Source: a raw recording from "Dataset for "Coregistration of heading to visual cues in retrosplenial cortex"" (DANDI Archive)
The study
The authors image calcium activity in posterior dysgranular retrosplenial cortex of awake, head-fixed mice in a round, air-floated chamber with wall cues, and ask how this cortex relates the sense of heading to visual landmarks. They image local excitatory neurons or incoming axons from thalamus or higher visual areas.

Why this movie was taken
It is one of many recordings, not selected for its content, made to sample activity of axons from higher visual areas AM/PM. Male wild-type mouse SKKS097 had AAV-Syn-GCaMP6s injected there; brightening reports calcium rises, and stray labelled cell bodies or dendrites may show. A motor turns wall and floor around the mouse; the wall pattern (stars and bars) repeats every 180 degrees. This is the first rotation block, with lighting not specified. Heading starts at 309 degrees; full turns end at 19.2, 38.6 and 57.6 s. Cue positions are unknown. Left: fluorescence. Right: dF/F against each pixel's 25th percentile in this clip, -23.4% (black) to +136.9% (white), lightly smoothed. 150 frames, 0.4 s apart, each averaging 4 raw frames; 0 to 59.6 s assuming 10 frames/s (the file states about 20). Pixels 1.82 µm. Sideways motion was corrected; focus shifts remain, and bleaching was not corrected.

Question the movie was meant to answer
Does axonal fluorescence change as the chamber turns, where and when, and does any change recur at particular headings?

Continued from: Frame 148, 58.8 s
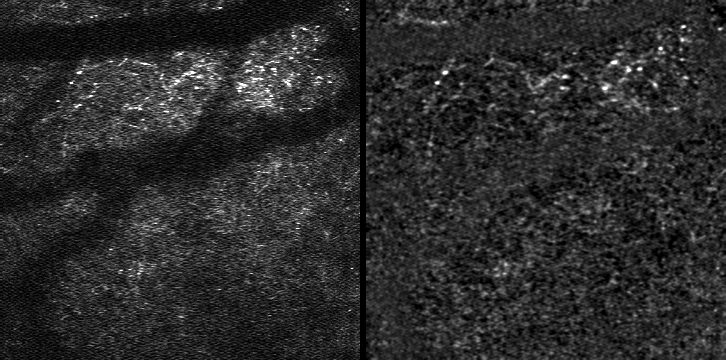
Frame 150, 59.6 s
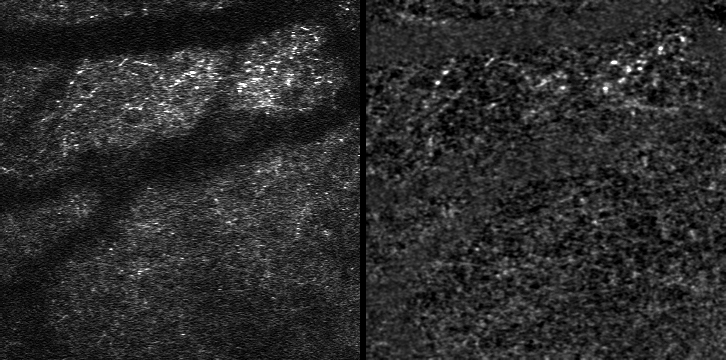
Bouton-like puncta in the patch's far lobe still hold raised signal, now about 2 s after they gathered, and by 59.6 s several line up in a slanting row, as varicosities along one firing axon might. Other puncta in the lobe are lost meanwhile, so a shift in which boutons lie in focus could also produce the row. Two bright puncta at the patch's opposite end persist too. The kinked process breaks up, leaving a short piece by 59.6 s, while the line beyond the upper vessel fades; calcium clearing or depth movement could explain either. A faint thin process just above the lower vessel extends from 59.2 s, only weakly above baseline.

The clip ends about 40 degrees into the fourth turn. Its best candidate for landmark-related activity is the long process, already raised at the start and then rising near 155 degrees in all three turns and again near 320 to 340 degrees in each, once per repeat of the wall pattern. Its quick rises and slower falls favour axonal firing, and the narrow vessel shadow faded clearly only at 27.6 s and about 47 s. Focus also moved, so landmark-driven firing is likely but unproven, and no synchronous axonal response accompanied turning.

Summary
Axons from higher visual areas AM and PM bring visual signals into retrosplenial cortex. Their spikes admit calcium, which triggers transmitter release from boutons and brightens GCaMP6s. Signal changes were local, with no synchronous response to turning. One long process in the bright patch was already raised at 0.0 s and then rose about every half turn: at 8.4, 18.0 (weakly), 27.6, 36.0, 46.8 and 56.0 s. Most rises took about 1 s and fell to half in 1 to 2.5 s, as GCaMP6s would. Branched fibres in the patch also brightened about every half turn, at another phase, near 5, 15, 25, 33, 44 and 54 s. Other signals did not recur clearly: a process above the lower vessel at 10.4–14.4 s, and late puncta in the far lobe. Slow drift and brief focus changes, notably near 27.6 and 50 s, mix with these signals. The uncertain frame rate affects the decay times but not the spacing by heading.

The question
Largely yes. Axonal fluorescence changes during rotation, mainly in thin processes and puncta of the patch, and much of the change recurs every 180 degrees, like the wall pattern. The long process reaches half its rise near 143–145 degrees in all three turns and between about 304 and 332 degrees in the other half of each. Across the field, fine detail varies most strongly at two cycles per turn, with little at one. Pixels with this rhythm peak at many pattern positions, as differently tuned axons would. The same rhythm appears in another recording from this mouse and one from SKKS098. It is weak or absent in two from SKKS103, for which no 180-degree repeat is listed. Landmark-driven activity is therefore the better explanation. It is not proven, because movement evoked by the pattern could shift focus on the same schedule.

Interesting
First, different axons seem to prefer different parts of the pattern, the long process and branched fibres almost alternating. Rat dysgranular retrosplenial cortex has cells with two opposite preferred directions (PMC6055052), and inputs repeating twice per turn could help to build them. I am moderately confident of the repeat, less so that all of it is firing. A calcium-insensitive red marker in the same axons, and rotation in darkness, would separate firing from focus.

Second, the long process was less regular in one half of the turn: weak at 18.0 s, early at 36.0 s and interrupted near 56.8 s. The axon might be sensitive to an unrepeated cue or to heading itself, or focus may differ there. My confidence is low. Many turns, with the wall shifted relative to the floor, would test this.

Third, the bead cluster near the upper vessel stayed raised for about 6 s from 52.4 s, across more than 110 degrees. Its boutons might follow arousal or locomotion rather than heading. I am moderately sure it is not sharply tuned, but unsure that it is activity. Simultaneous pupil and running measurements, with fast volumetric imaging, could test this.

